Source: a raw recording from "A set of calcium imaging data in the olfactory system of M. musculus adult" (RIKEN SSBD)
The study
The authors use in vivo two-photon GCaMP imaging at several stages of the adult mouse olfactory system, comparing activity during nasal airflow and during odors at several dilutions.

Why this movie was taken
It is one trial of a concentration series with amyl acetate and ethyl hexanoate; here amyl acetate 1:100 (odor and dilution inferred from the file label). The mouse is tracheotomized, with artificial sniffing, one cycle per 0.6 s (inferred). GCaMP3, brighter when calcium rises, is in olfactory bulb mitral/tufted cells, probably their dendrites in glomeruli (inferred). Both panels show the same 509 x 24 µm strip, 0.66 µm per pixel. Top: gray fluorescence, fixed contrast, lightly smoothed. Bottom: dF/F against the 48-53 s mean, 4 µm blur: black no change, red +30%, yellow +80%, white +150% or more, blue -25%, cyan -50%. The 207 frames, 0.106 s apart, are each the mean of 3 scans and cover 48.0-69.8 s of a 73 s recording. Stimulus times are not recorded; onset near 55 s is inferred from sampled trials of the series, and the offset is unknown. No motion or bleaching correction; detector offset not subtracted.

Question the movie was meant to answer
Does calcium in this strip change during the odor trial, and if so where, when and in which direction?

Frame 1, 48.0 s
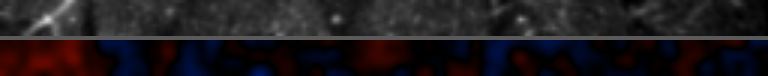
Mitral and tufted cells are the output neurons of the olfactory bulb. Each usually sends one apical dendrite into a single glomerulus, where its tuft receives glutamate from sensory axons that share one odorant receptor. Periglomerular and short-axon cells inhibit these tufts and the sensory terminals, so an odor can raise calcium in some glomeruli and lower it in others. GCaMP3 reports that calcium with a lag of a few hundred milliseconds, blurring spikes and synaptic input together. In this tracheotomized mouse, airflow is pulled through the nose every 0.6 s, which can itself drive sensory neurons through mechanical stimulation or trace odors. The trial asks which tufts respond to amyl acetate at 1:100.

The strip is now in its pre-odor state. Mottled neuropil, probably dendritic tufts, is interrupted by darker gaps that could be glomerular borders or vessels. A bright branching process, probably a dendrite, crosses one end, and a few compact spots may be dendrites in cross-section or small somata. The territory around that process sits modestly above its own baseline mean, perhaps from spontaneous or airflow-driven activity, though one frame cannot separate this from slight tissue movement. Elsewhere, weak patches of both signs look like baseline fluctuation and noise.

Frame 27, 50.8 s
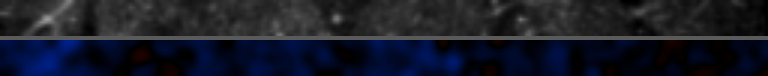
The tufts are at rest, yet airflow already paces their calcium. Around the bright branching process the signal swings from about +10% to 5-10% below its baseline mean, with highs near 48.0, 48.6, 49.3, 49.8 and 50.4 s and lows about halfway between. The elevation noted at 48.0 s was therefore one phase of a rhythm. Its 0.6 s spacing over five consecutive cycles matches the imposed sniff, as expected if each airflow pulse excites sensory axons; sniff-locked sensory input is common in mouse glomeruli [PMC7378796]. Mechanical stimulation and trace odors would look the same here.

Other territories swing more weakly: at 49.8 s much of the strip is only a few percent up, and some neuropil beyond the compact bright spot stays at baseline. Neighbouring glomeruli probably differ in their coupling to airflow. The tissue does not shift sideways with the rhythm, although small movement in depth cannot be excluded. Nothing yet resembles an odor response.

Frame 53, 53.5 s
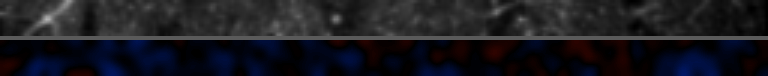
The tufts keep following airflow before the inferred odor onset, and individual territories add occasional bursts of their own. At 51.0-51.1 s, calcium climbs to about +15%, locally +25%, in a stretch of middle neuropil roughly 90 µm wide, ending sharply at the dark gap beside the compact bright spot. That is about the width of a glomerulus, so it may be one glomerulus's tufts sharing a stronger sensory input on that cycle. It fades by 51.3 s. The neuropil beyond the gap has its own weaker highs, to about +8-9%, near 52.3 and 52.9 s.

Around the branching process, peaks continue near 51.6, 52.2, 52.8 and 53.4 s, but their height falls from about +6% to baseline. The sniff timing is thus kept while the size of each cycle's response varies, probably through changing sensory drive or local inhibition. The sharp border of the burst favours neural activity over tissue movement. None of these rises persists.

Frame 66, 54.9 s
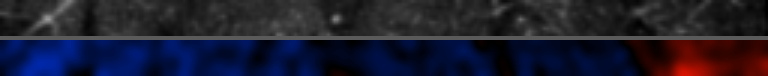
Tufts at the end of the strip opposite the branching process begin to diverge from the rest. That stretch, about 90 µm long and possibly a single glomerulus, makes only a small rise to about +6% at 53.9 s. At 54.9 s it reaches about +10%, with spots near +25%, more than at any earlier moment and beyond the dark gap. Glutamate from sensory axons could drive this, and it falls near the inferred odor onset, though one frame cannot establish an odor response.

Elsewhere calcium keeps dipping once per airflow cycle, near 53.7, 54.3 and 54.9 s, with recoveries between. These dips continue the earlier rhythm: they are deepest around the branching process, at about 10% below baseline, and small in the neuropil next to the end stretch. Such territory-specific depth, without any sideways shift of the dendrites, fits troughs in airflow-driven activity better than movement of the tissue, though movement in depth is not excluded.

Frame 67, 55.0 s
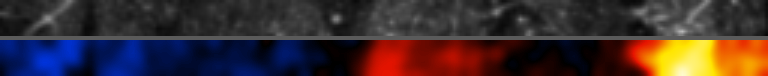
The tufts in the end stretch, opposite the branching process, are now strongly activated. In about 0.1 s their calcium jumps from about +10% to about +80%, peaking well above +100%, and a thin process and the surrounding neuropil brighten in place. This far exceeds any earlier fluctuation, so the rise at 54.9 s now looks like the start of a response, probably to amyl acetate given the inferred onset.

A second stretch, about 100 µm long and starting just past the compact bright spot, switches from slightly below baseline to about +20%, locally +30%. The neuropil between the two active stretches stays near baseline, as expected if separate glomeruli receive axons with different odorant receptors. The end stretch's earlier, larger rise could mean a better-matched receptor.

The branching process's territory slips from 11% to 14% below baseline. It was already at the low of its airflow cycle, so suppression cannot yet be told from an ordinary trough. Movement alone would hardly produce such a large, bounded rise.

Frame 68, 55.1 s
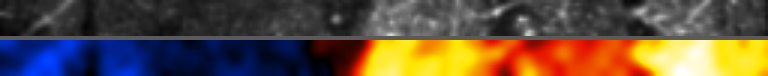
The odor-evoked excitation is spreading to more tufts, with staggered onsets. Within 0.1 s, calcium in the second stretch, just past the compact bright spot, climbs from about +20% to about +80%, while the end stretch rises further, its core reaching +120% and more. The neuropil between them jumps from baseline to about +40%. This corrects my earlier reading: those tufts were delayed, not unresponsive. Their sensory axons may carry a receptor that responds more slowly to this odor; lateral excitation or out-of-focus light from the neighbours could also contribute. Fine dendritic texture brightens in place across all three territories, supporting a calcium rise over tissue movement.

The response stops sharply near the bright spot, probably at a glomerular border. Beyond it, the branching process's territory sinks slightly further, to about 16% below baseline. In earlier cycles it had recovered to near baseline within 0.2 s of each low; this time it does not. That missing rise is the first hint that the odor suppresses these tufts.

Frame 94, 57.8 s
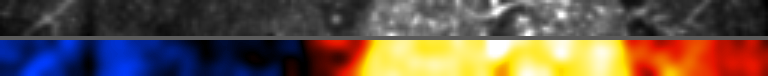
The odor-activated tufts are now separating by time course, and airflow still times their input. By 55.5 s the end stretch is near +150%, the display's ceiling, and the middle and second stretches exceed +110%. The end stretch, first to rise, is also first to fade: it pulses once per 0.6 s cycle on a falling envelope and is down to about +40% by 57.8 s. The second stretch swings between about +110% and +145% on every cycle, and the middle stays near +115-145%. With neighbours sustained, odor offset cannot explain the end stretch's decline; receptor adaptation, or feedback inhibition of its axon terminals or tufts, probably can. The gap around the compact bright spot rises to about +20-25%, probably partly out-of-focus light.

The branching process's territory falls to about 20% below baseline as the others rise, and stays low; neuropil beside it drops about 15%, while neuropil nearer the spot barely changes. The airflow rhythm around the process also shrinks, from about ±7% to ±1-3%. A bounded, lasting drop that damps the rhythm favours suppression, by short-axon or periglomerular inhibition or by reduced sensory drive.

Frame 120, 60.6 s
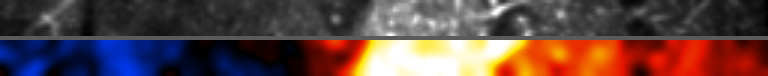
The odor-activated tufts continue to separate, each pulsing with the airflow. The middle glomerulus leaves its plateau: its calcium stays near or above +100% until 58.8 s, then falls, pulse by pulse, to about +65% by 59.6 s and +35-45% by 60.6 s. The second stretch simply keeps cycling between about +100% and +145% every 0.6 s. Because these neighbours diverge, odor offset cannot explain the middle's decay; receptor adaptation, overdriven sensory neurons or presynaptic inhibition of particular axons could. In trials of this strip with weaker amyl acetate the middle falls less by this time, so its decline probably depends on the strong dose. The bright curved process at their border stays high with the second stretch, so it probably belongs to that glomerulus.

The end stretch's pulses shrink steadily, from about +70% at 58.1 s to +30% at 59.8 and 60.6 s.

The branching process's territory stays 7-19% below baseline, its airflow rhythm slowly re-emerging. The process remains sharp and in place, favouring sustained suppression over a focus change without proving it.

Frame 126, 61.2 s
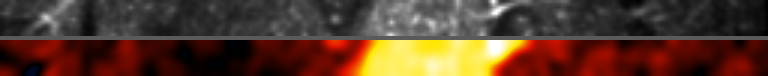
The suppressed tufts around the branching process are released, probably because the odor has just ended. Their calcium goes from about 14% below baseline at 60.9 s to 8-10% above by 61.1-61.2 s, the height of an ordinary pre-odor airflow peak. The adjoining neuropil, which had been about 15% low, rises by the same amount, while neuropil nearer the compact bright spot changes only slightly. The step is thus largest where the odor had lowered calcium most. In four other trials of this strip, with either odor, the same territory also steps up between about 60.9 and 61.3 s, so stimulus offset near 61 s explains it better than chance movement. The dendrites do not shift sideways during it.

The odor-excited tufts have not yet all followed. The second stretch still pulses, between about +90% at 60.9 s and +115% at 61.1 s, as expected if the last odor in the nose is still clearing or GCaMP3 lags. The middle decays from about +55% at 60.7 s to +15% by 61.2 s, and the end stretch makes one more small pulse, to about +10%.

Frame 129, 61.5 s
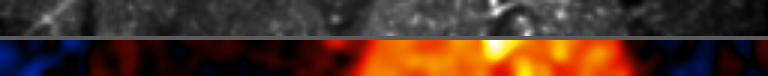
The tufts of the middle glomerulus receive another airflow pulse just as those of the second stretch lose their drive. From about +15% at 61.2 s, the middle tufts reach roughly +50%, with spots near +80%, at 61.4 s, then level off. Compact dendritic spots brighten in place and the rise stops sharply before the end stretch, which stays near baseline, so movement is an unlikely cause. Pulses at 60.0 and 60.7 s reached about +55-65%, so this continues a train rather than starting a new response, with peaks now falling later in the airflow cycle than at the height of the odor.

The second stretch falls from about +100% to +50%, as expected within half a second of odor offset near 61 s. Its collapse beside an active neighbour could also involve lateral inhibition.

The bright border process begins to fall at the same time, but more slowly, so it may still belong to the second glomerulus with slower calcium clearance. The branching process's territory dips slightly below baseline again, which is the next trough of its resumed airflow rhythm.

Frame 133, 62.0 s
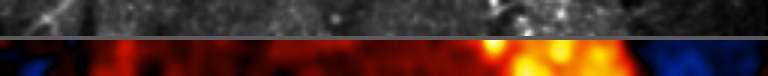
The tufts of the second stretch have probably lost their sensory drive, while the middle glomerulus keeps receiving it in pulses. Calcium in the second stretch declines smoothly from about +50% at 61.5 s to +15% by 62.0 s, a decay of about a third of a second, as expected if GCaMP3 is relaxing after input stops. The middle tufts fade to about +30% by 61.8-61.9 s, then jump to about +65% at 62.0 s, with compact dendritic spots brightening in place.

This rise comes about 0.6 s after the last, one airflow cycle, so each sniff is probably still driving the middle tufts. Residual odor alone is a poor explanation, because even 1:8100 amyl acetate excites the second stretch strongly in another trial, and here that stretch is falling silent. An afterdischarge of one receptor's sensory neurons, or relief from an overdriven state, fits better. The border process fades more slowly than the second stretch.

The end stretch sinks to about 5-10% below baseline, possibly through post-response inhibition. Neuropil beside the branching process's territory peaks near +20% at 61.9 s and falls again, one airflow pulse somewhat larger than before the odor.

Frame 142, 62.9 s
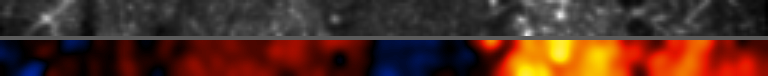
The tufts of the middle glomerulus keep receiving pulsed excitation, and those of the end stretch are now reactivated. Middle calcium peaks near +85% at 62.1 s, sags to about +45% by 62.4 s, then reaches about +95% at 62.7 s before fading again. The spacing stays near 0.6 s, strengthening the case that airflow times its input, but the peaks now come roughly half a cycle later than they did at the height of the odor. The growing peaks suggest increasing drive or summation of slowly decaying GCaMP3 signals; release from inhibition or recovery from adaptation could contribute.

The end stretch climbs from below baseline to about +10% at 62.3 s, slips back by 62.6 s, then reaches about +35%, locally above +50%, at 62.9 s. Its thin process brightens in place, favouring calcium entry over movement. This is several times larger than its pre-odor fluctuations, so it is a delayed after-response to the odor rather than a return to resting activity.

The second stretch settles just below baseline, locally by about 10%, probably a post-response undershoot. The border process fades too, more slowly. The branching process's territory keeps its ordinary airflow rhythm.

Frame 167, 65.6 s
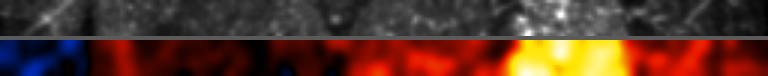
The middle glomerulus's tufts are now in sustained, airflow-paced activity. Their calcium peaks near +100% about every 0.6 s, at 63.2, 63.9, 64.4, 65.0 and 65.7 s, and falls to about +65% between. The peaks no longer grow, so drive and GCaMP3 decay probably now balance.

The end stretch pulses at the same rate, up to about +50%, but peaks near the middle's lows. It peaks at the same point of the airflow cycle as during the odor, so the shift lies in the middle, whose peaks come about 0.3 s later than they then did. Its sensory neurons may fire later in the sniff, or inhibition may delay its tufts; alternating inhibition between the two is not required. Movement is unlikely, since one territory changed its timing while its neighbours did not.

The second stretch recovers from its undershoot, reaching baseline by 64.2 s, about +15% by 65.1 s and +20-25% by 65.6 s. Dendritic texture brightens in place, so returning input is likelier than movement. The branching process's territory cycles between about baseline and 15% below, averaging slightly under its resting level.

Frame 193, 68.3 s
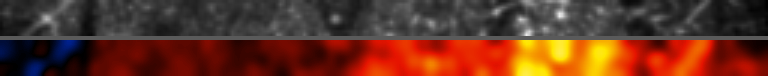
The middle glomerulus's tufts stay in airflow-paced activity without building further. Their calcium still peaks near +100% every 0.6 s and falls to about +60-65% between, at an unchanged point in the airflow cycle. This strengthens the case for sniff-timed input outlasting the odor, with drive and GCaMP3 decay roughly balanced.

The second stretch dips slightly, then climbs to about +35% by 67.4 s and mostly holds. Its compact dendritic spots brighten in place, suggesting returning input that remains far weaker than the odor response and is only weakly pulsed.

The end stretch and the branching process's territory both peak near the middle's lows. Each is at about the same airflow phase as before the odor, so they need not be inhibited by the middle; they simply keep their own timing while the middle fires late. Movement in depth is not excluded, but it would have to act differently on neighbouring glomeruli. The end stretch's pulses shrink from about +40% to +30%. Beside the dark gap, neuropil flares to about +30% at 67.8 s and fades, larger than its pre-odor peaks.

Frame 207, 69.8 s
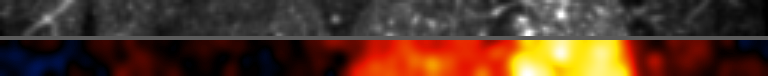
The middle glomerulus's tufts remain in airflow-paced activity as the record ends. Their calcium reaches about +95-100% at 68.6, 69.3 and 69.8 s and falls toward +55-60% between. These highs share the same part of the 0.6 s cycle as the earlier post-odor peaks, so each sniff probably still triggers input long after the other odor responses collapsed. The second stretch holds near +35-40% with little pulsing, suggesting weaker returning drive.

The end stretch still pulses when the middle is low, but weakens: its highs go from about +30% at 68.3 and 68.8 s to +25% at 69.5-69.6 s, and it is near +10% at 69.8 s. This probably reflects fading drive. The branching process's territory keeps its airflow rhythm, with lows about 10-13% below baseline near 68.7 and 69.3 s and highs just above baseline near 68.4, 68.9 and 69.6 s. These tufts have thus returned to airflow-driven activity much like that before the odor, on a slightly lower mean.

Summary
Mitral and tufted cells collect odor-receptor input through dendritic tufts in glomeruli, where local interneurons can inhibit them; GCaMP3 reports the resulting calcium with a lag. From 48 to 54.8 s, the tufts followed the 0.6 s airflow cycle, most clearly around the branching process (about ±7%), with brief local rises to about +15%. By 55.0 s, the end stretch had surged to about +80%. The second stretch, just past the compact bright spot, reached that level about 0.1 s later, and the middle territory joined at 55.1 s. Each is roughly glomerulus-sized, so they are probably separate glomeruli. At the same time, calcium around the branching process fell to about 20% below baseline and its airflow rhythm shrank.

The excited territories pulsed with airflow and then diverged. The end stretch faded first, to +40% by 57.8 s. The middle fell after 58.8 s, while the second cycled between about +100% and +145%. Near 61.0 s the branching process's territory recovered within 0.2 s; by 62.0 s the second had decayed, and it was just below baseline at 62.9 s. The middle kept pulsing, with peaks growing again from 62.0 s, and was still near +100% at 69.8 s. The end stretch returned near 62.9 s and the second partly recovered from about 65 s.

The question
Yes, calcium changes, in both directions. It rises strongly in three territories at 55.0-55.1 s and falls in the branching process's territory from 55.0 to 61.0 s: 60.6 s shows the second stretch outlasting both neighbours, 62.9 s shows the middle active with the second below baseline, and 69.8 s shows the middle and second still raised. Size, sharp borders and brightening dendritic texture make movement an unlikely cause of the rises.

The decrease is probably real too. It is bounded and recovers in a step near 61 s, without sideways displacement. The same territory falls near 55 s and steps up at 60.9-61.3 s in four other trials, which suggests an odor pulse of about 6 s. Movement in depth was not measured. Whether the decrease is inhibition remains open: in other work, mitral/tufted suppression was nearly always accompanied by reduced glutamate input [PMC8059884].

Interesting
First, the odor suppresses the tufts that airflow drives most clearly, and the airflow rhythm there weakens with them. I am fairly sure of the decrease and its timing, less so of its cause. Imaging glutamate release in the same glomerulus, and blocking GABA receptors, would separate less input from more inhibition.

Second, the middle tufts keep pulsing for more than 8 s after the probable offset, with peaks about 0.3 s later in the cycle than at the height of the odor, while the end stretch and the branching process's territory keep their timing. In trials at 1:2700 and 1:8100 the middle instead falls below baseline. Residual odor alone is a poor explanation, since 1:8100 strongly excites the second stretch, which falls silent here. Overdriven sensory neurons that recover and keep firing are a guess. Recording valve timing, repeating the strong dose and imaging the sensory axon terminals would test it.

Third, the bright curved process at the border of the second and middle stretches begins to fall with the second but decays about three times more slowly (roughly 0.9 against 0.3 s). It may belong to the second glomerulus with slower calcium clearance. I am fairly sure of the timing but unsure of its identity. A z-stack or single-cell dye filling could trace it, with repeated trials to compare decay.

